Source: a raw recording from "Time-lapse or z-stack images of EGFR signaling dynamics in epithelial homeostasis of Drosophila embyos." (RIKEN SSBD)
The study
The authors film living Drosophila embryos from about stage 10-12 onward by confocal microscopy (Olympus FV1000), asking how EGFR-ERK signalling and contact with the vitelline membrane bear on epithelial integrity. The collection includes control and Egfr mutant embryos, intact or laser-wounded, cultured mutant tissue fragments, and embryos with an ERK sensor.

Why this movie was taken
It is one of several close-ups of zygotic Egfr[f24] mutants, here the ventral thorax; no wounding is mentioned for it. Starting stage was not recorded (about 10-11, inferred). Top: Par6-GFP (grey), marking apical epithelial junctions. Middle: same field, Par6-GFP green, histone-RFP (chromatin) magenta. Both are maximum projections of 60 planes 0.5 µm apart, so depth is lost. Bottom: 1 µm thick x-z section along the horizontal centre line, coverslip side up. Smooth green surface haze is probably vitelline membrane autofluorescence. 121 frames, one every 3 min, 0-361 min; 0 is the first frame, not a developmental stage. 0.187 µm/pixel. Thirteen black frames are missing time points. The focus range was shifted during recording; there is no bleaching or drift correction.

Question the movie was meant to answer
How do the cells, junctions and nuclei of the ventral thoracic epithelium behave over time when EGFR function is lacking?

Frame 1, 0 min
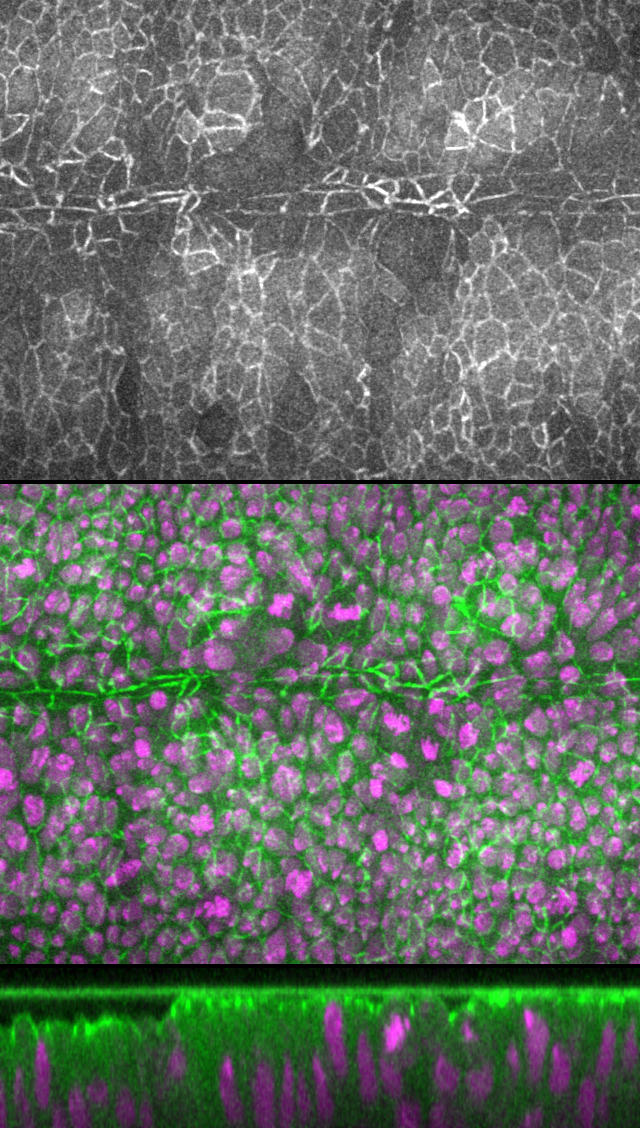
This is the ventral ectoderm of the embryonic thorax, a single-layered epithelium divided by the ventral midline. Its cells are held together by apical junctions, positioned with the help of the Par6-aPKC complex, and face the vitelline membrane. From other work, at about this age the sheet divides and sheds neuroblasts inward while the remaining cells must reseal and become epidermis. Midline cells normally help release the EGFR ligand Spitz, and EGFR-ERK signalling supports ventral fate and survival. These zygotic Egfr mutants test whether the sheet can stay intact without that input.

At the start, the epithelium is largely continuous: Par6 outlines a closed mesh, and in section it lies apically above tall, columnar nuclei. Along the midline, Par6 forms bright, nearly parallel lines, suggesting aligned and perhaps tensed junctions. Cells are dividing, as condensed chromatin and a metaphase-like plate beside the midline show; some broad, Par6-poor apices are probably rounded mitotic cells. Apical areas are uneven, with clusters of small, strongly outlined cells that may be constricting or ingressing. Part of the surface already lies below the vitelline membrane while the rest touches it; this could be a normal furrow, so it is not yet evidence of a mutant defect.

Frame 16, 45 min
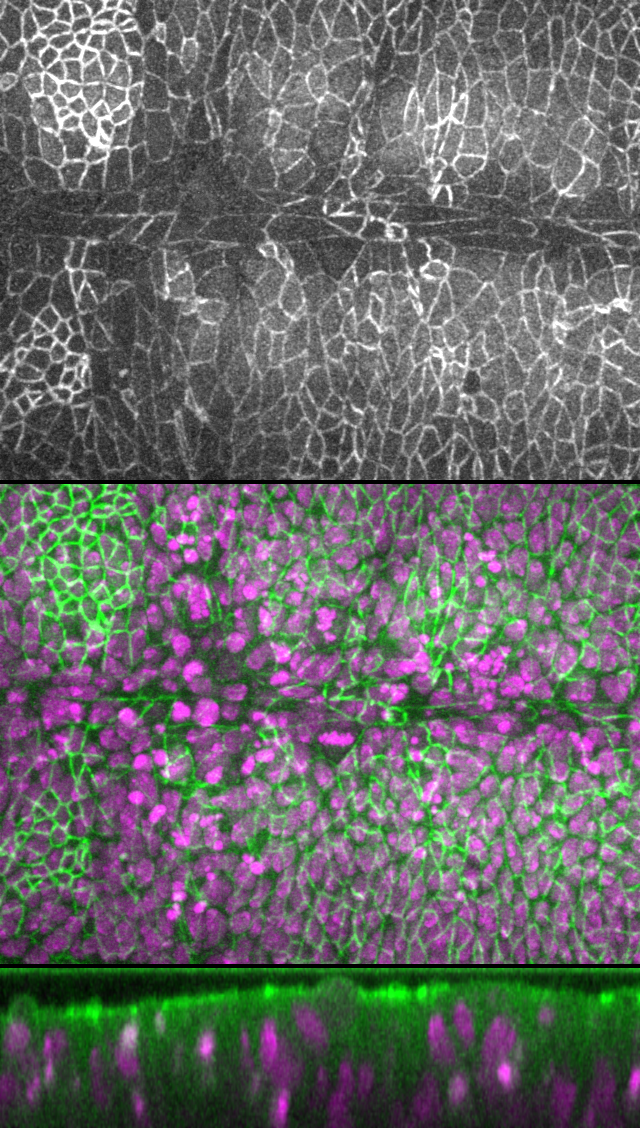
Two groups of ectoderm cells, one on each side of the midline, are apically constricting. From about 15 min their Par6 outlines stand out, and by 45 min the apices have tightened into small, strongly outlined polygons, while neighbours in the same planes remain larger and fainter. The paired position suggests salivary gland placodes, placing this end in the labial segment, just anterior to the thorax. If so, this is normal morphogenesis that does not require zygotic EGFR.

Posterior to them, bright, compact chromatin balls and small clumps accumulate from about 24 min. Some are probably pyknotic nuclei of dying cells, as expected without EGFR survival signalling, but mitosis contributes too: beside the midline, a metaphase cell with a broad, Par6-poor apex bulges from the surface in section, supporting the earlier reading of such apices as mitotic.

Midline apices are now broader and lengthened along the body axis. In section, a gap to the vitelline membrane has spread across the midline region, yet Par6 shows no clear tear.

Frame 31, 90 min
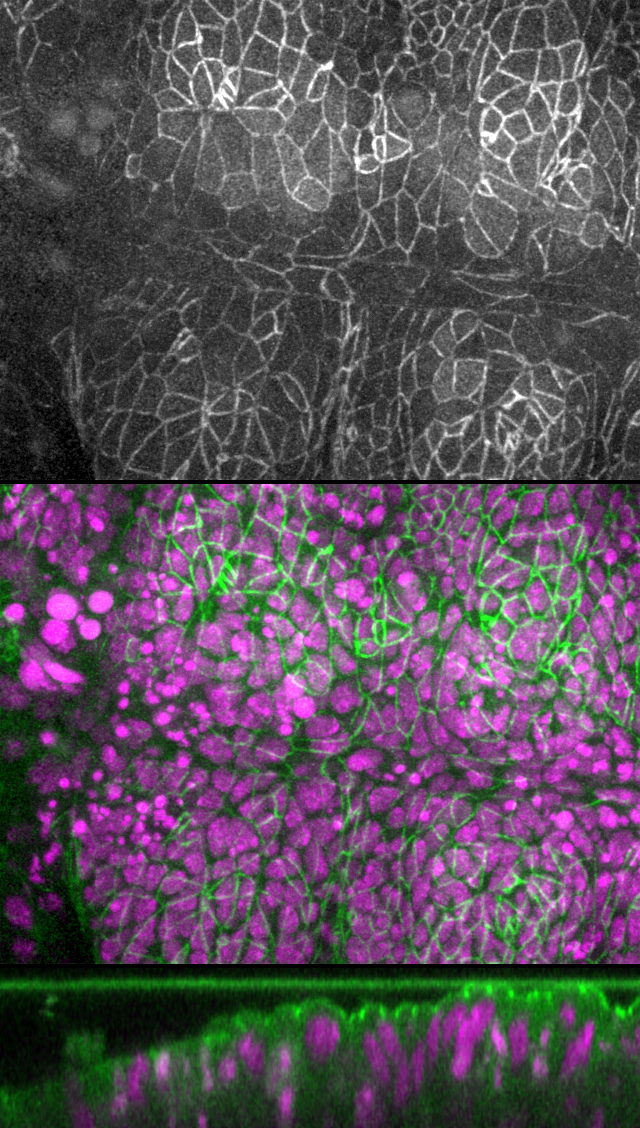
The ventral ectoderm is now losing cells to probable apoptosis, most heavily at the anterior thorax and around the midline. From about 66 min, the compact chromatin balls noted earlier give way to clusters of smaller round bodies, too numerous and fragmented for mitosis, which strengthens the reading of death without EGFR survival signalling. Larger condensed chromatin bodies appear anteriorly and change position between frames. They are probably shed cells or corpses, as isolated Par6-positive bodies in the gap below the vitelline membrane also suggest.

The placodes tighten further into small, crowded apices and lie deeper, consistent with early salivary gland invagination. The tissue also slides roughly 15 µm anteriorly, however, carrying them almost out of view by about 84 min, so completed invagination is not seen. The anterior midline drops away too, so its missing Par6 outlines could reflect depth as well as junction loss.

Posteriorly, the sheet still holds together. Many apices have broadened, perhaps spreading to replace lost neighbours, and some converge in rosettes around small, bright apices, as expected around departing cells. Narrow cells between these patches may mark forming segmental furrows.

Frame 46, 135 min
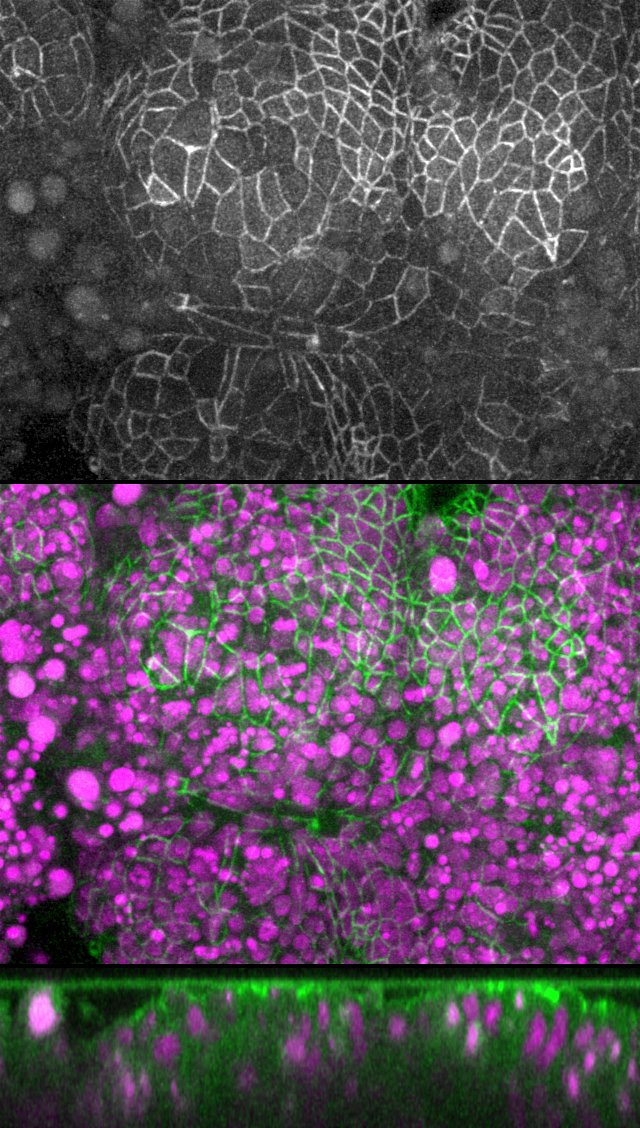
Cell death now extends from the anterior thorax into the posterior ectoderm, yet junctions mostly outlast it. Small, compact chromatin bodies multiply through 105-135 min, most densely anteriorly and around the posterior midline. The Par6 mesh where they accumulate is only locally interrupted, around the posterior midline and anterior to the thoracic bulges. On the flank that now tilts away, the outlines are dim, probably because they lie deeper, but at 135 min they still join into closed polygons, with rosettes at 117 min. Dying cells are therefore probably removed or held beneath the sheet while neighbours keep their contacts. In section, nuclei look sparser and less regularly columnar. A large, chromatin-bright body now lies in the gap outside the sheet, supporting the earlier reading that such bodies are shed cells or corpses.

Anteriorly, the midline cells are drawn into long, narrow shapes converging on a bright Par6 knot but stay joined to both flanks, suggesting that survivors stretch as neighbours disappear.

On the opposite flank, cells between segments align into narrow rows, and a lateral pit opens from about 114 min, so furrowing or invagination continues there. Part of the sheet has moved closer to the vitelline membrane, so the gap noted earlier is not steadily widening.

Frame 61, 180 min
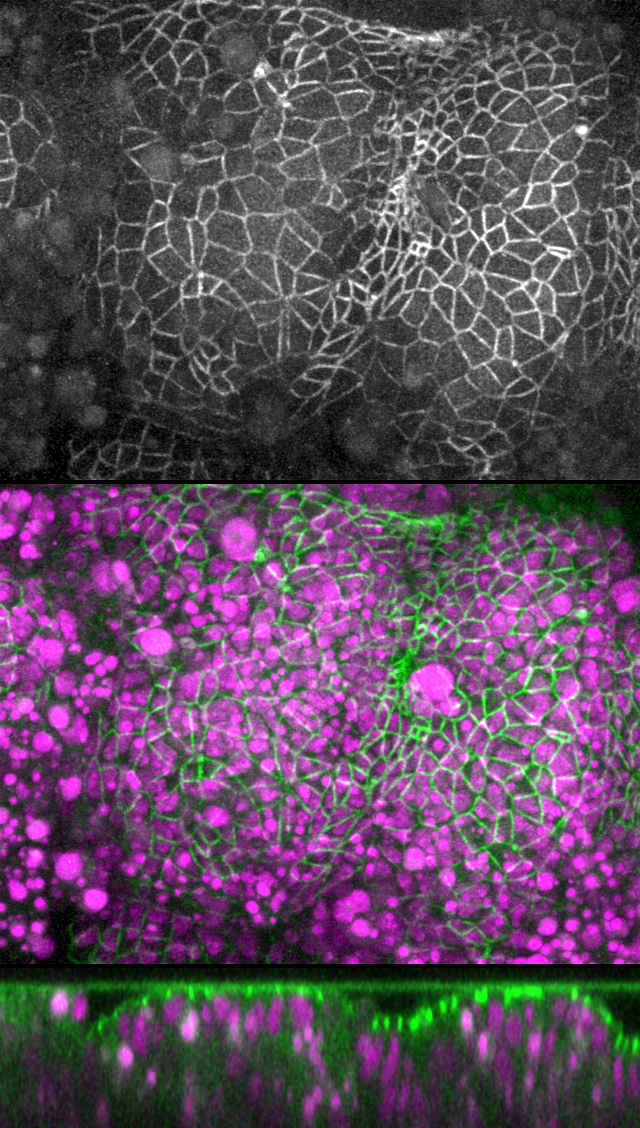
The flank ectoderm is being drawn toward the ventral midline. The lateral pit and cells on the neighbouring bulge travel about 30 µm ventrally, but the midline strip shifts only about 10-14 µm, so the sheet between the bulge's cells and the midline narrows from roughly 36 to 20 µm. Whole-embryo rotation alone would carry both nearly together; contraction and loss of ventral cells probably also pull the flank in. The ventral surface is not obviously torn: dim, thin Par6 outlines still link both flanks anteriorly.

The pit first appears as a rosette of tightly constricted, Par6-rich apices, then by 174 min narrows into a slit continuous with a furrow between two smooth segmental bulges. Its position suggests a tracheal pit; in other work mitosis can drive tracheal invagination, alone or together with EGFR signalling [PMC6707767]. In section, the closely spaced junctions dip below the vitelline membrane without an evident break: bending, not rupture. By 177 min a straight, Par6-rich border has come into view dorsal to the pit, with no mesh beyond it.

Small chromatin balls remain crowded anteriorly, yet many lie beneath a connected Par6 mesh, so surviving cells probably keep the surface sealed above them. A large chromatin-bright body, probably shed, lies beside the furrow.

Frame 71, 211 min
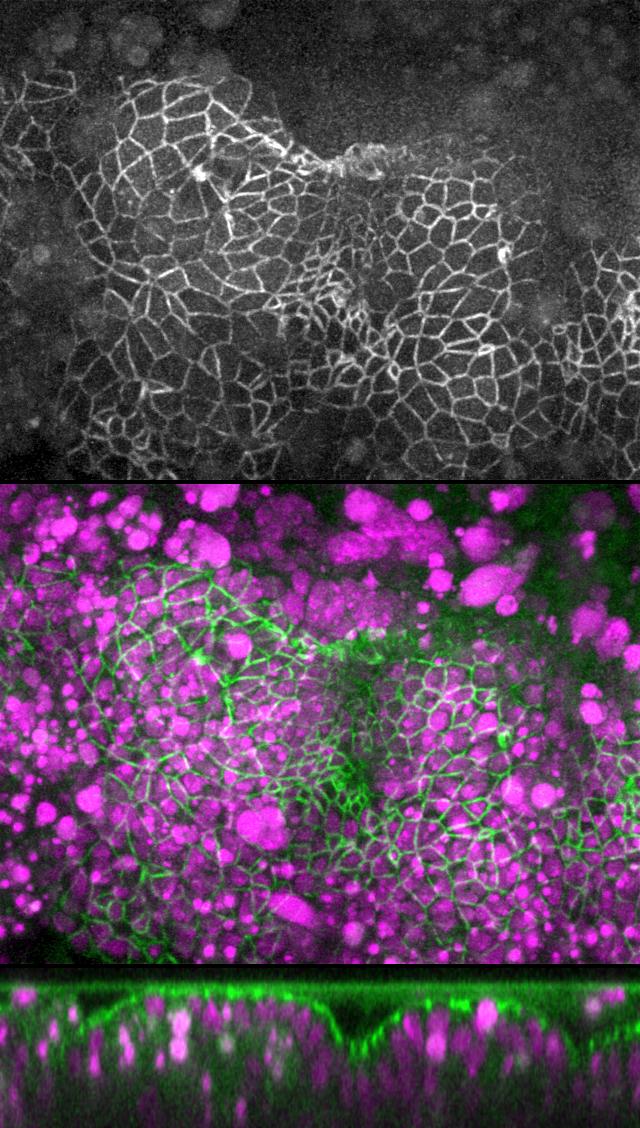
The flank ectoderm keeps moving toward the ventral side as one connected sheet while its probable tracheal pit goes deeper. Matching cells on both segmental bulges shift by roughly 20 µm, those near the dorsal border by 23-25 µm and some nearer the ventral side by only 12-18 µm. Neighbours largely stay together while the sheet shortens dorsoventrally, so pulling or compaction fits better than active crawling, and rigid rotation alone is unlikely.

Invagination is clearest at 196-202 min. Par6 lines the furrow and continues inward from its tip as a thin cord, probably the apposed apices of internalised cells. By 211 min the section crosses beside the pit, so the cord's disappearance is not evidence of retraction. This strengthens the tracheal reading.

The movement exposes more of the notched border on the dorsal side of the flank, beyond the pit, with crowded Par6 at the furrow and no mesh beyond. It could be the normal dorsal edge of the ectoderm, a free edge left by tissue loss, or a fold turning inward. Large, mobile chromatin-bright bodies beyond it are probably corpses or phagocytes holding them. Small balls remain abundant anteriorly, yet the Par6 mesh is mostly closed.

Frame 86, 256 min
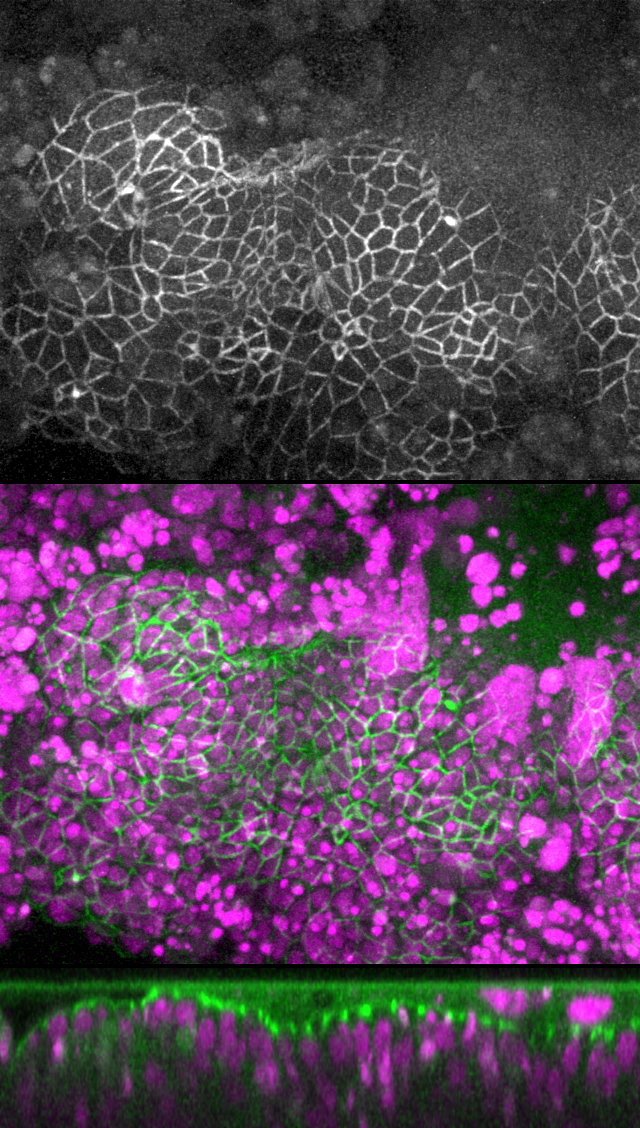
The surviving flank ectoderm stops moving ventrally and drifts back, while staying joined. From about 226 min its cells shift roughly 9 µm dorsally, and over the interval they also slide roughly 10 µm anteriorly, so relaxation of the earlier pull or a turn of the embryo fits better than growth. Apices between the two bulges look more open, and from about 241 min the section's steep V becomes a shallow dip over tall, closely packed nuclei. Because the section now crosses a more ventral level of the sheet, this does not show that the furrow is flattening. A darker depression persists further ventrally, so the tracheal pit has not clearly disappeared.

At the notched dorsal border, Par6 remains crowded in a band bridging the bulges. This could be a contracting edge or a fold seen edge-on; closure is not demonstrated.

Large histone-rich bodies change from rounded to wedge-shaped or elongated, and by 256 min some overlap the mesh. In section, two lie between the junctions and vitelline membrane, outside the epithelium. They are probably corpse-laden macrophages that escaped through a breach, though aggregates of shed cells remain possible. This qualifies the earlier idea that corpses accumulate mainly beneath the sheet.

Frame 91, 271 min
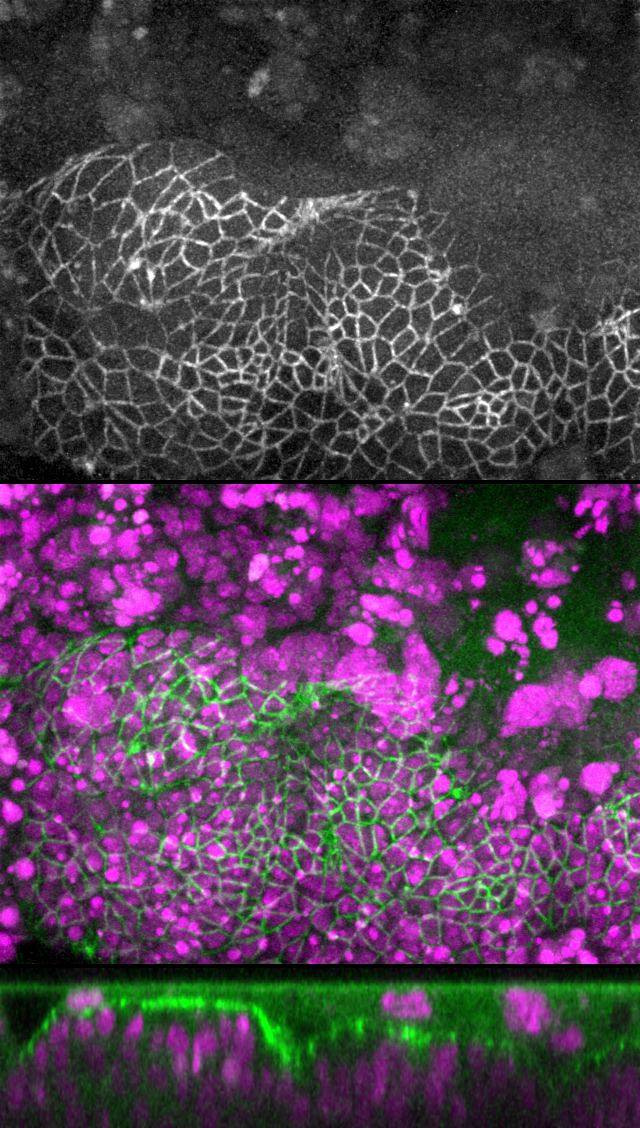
The surviving ectoderm reverses again and moves ventrally. From about 259 min, recognisable cells on both bulges shift together by roughly 15 µm, slowly at first and then faster, uncovering more of the area dorsal to the border, which has no Par6 mesh. The sheet stays connected into the next segment, so ventral contraction, recoil from the border or whole-embryo rotation fits better than cells detaching.

The border moves less than the bulges, making the notch shallower, and its Par6 band draws into a straighter, taut-looking line beside stretched apices. This could be a contractile edge or a fold turning over; no edges have met.

The section now crosses close to this border and shows a steep Par6-lined wall, so the relief between the bulges persists.

The large histone-rich bodies stay nearly in place while the mesh slides away from them, confirming that they are not part of the sheet. Their changing shapes favour corpse-laden macrophages.

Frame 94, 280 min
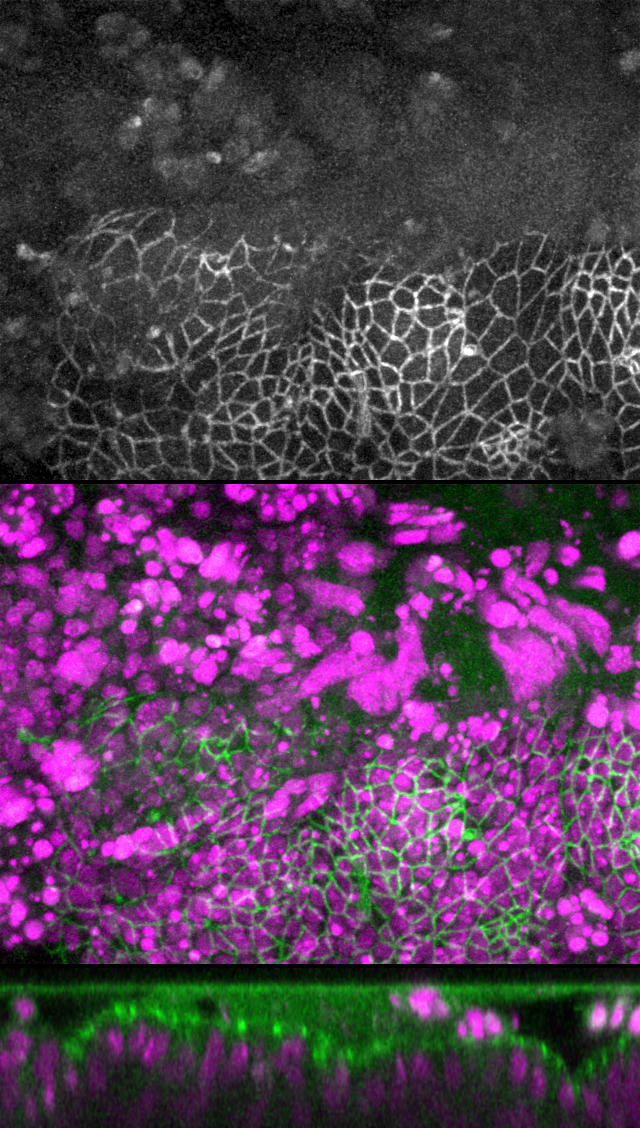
The anterior bulge sinks away from the vitelline membrane, and its border loses its taut appearance. The Par6 band across the notch is still present at 274 min, though looser and patchier, but is gone by 280 min, when outlines on this bulge are faint and interrupted. In section, its once flat, membrane-apposed surface is lower and rounded. The band may have released tension, broken or turned under with a fold; because depth and tilt also dim Par6, junction loss is not proven, but closure along this border looks less likely.

The posterior bulge and next segment keep a closed mesh and slide about 8 µm further ventrally. The Par6-rich seam between the bulges travels with them, so the furrow persists.

Large histone-rich bodies beyond the border become strongly elongated, and some now lie over the anterior mesh. Migrating, corpse-laden macrophages would fit, but the parallel, streaked profiles may partly come from movement during the z-stack, so shape alone is weaker evidence than I suggested at 271 min.

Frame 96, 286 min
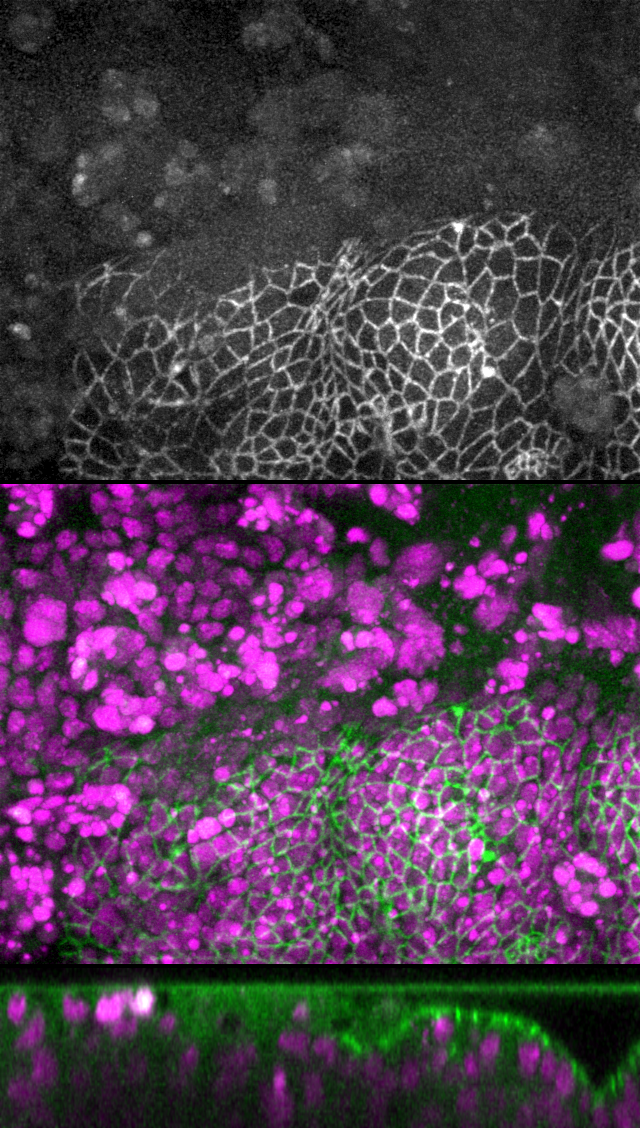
The flank ectoderm moves further ventrally, and the anterior bulge loses part of its dorsal rim. A sharp, closed mesh reappears in deeper parts of that bulge that looked broken at 280 min, so dimming there was probably depth or tilt. Along its border, however, a strip roughly 10 µm wide keeps only scattered outlines by 286 min, beside a smooth patch without polygons. Those cells have lost apical junctions or folded under. The anterior Par6 line drops out of the section because the sheet has left that level; the posterior bulge stays a smooth, Par6-lined dome beside a deep furrow.

Cells on the posterior bulge shift about 5 µm ventrally and posteriorly, yet more polygons appear along its dorsal border. They probably rise or unroll from a fold, favouring a fold over a simple cut edge there. The seam now reaches the border, so the notch has nearly gone. This could be unfolding or edges meeting; fusion is not shown.

The elongated histone-rich bodies resolve by 283-286 min into clusters of balls, so the streaking was transient, probably motion. One cluster over the posterior sheet moves opposite to it, as an unattached, corpse-laden macrophage would.

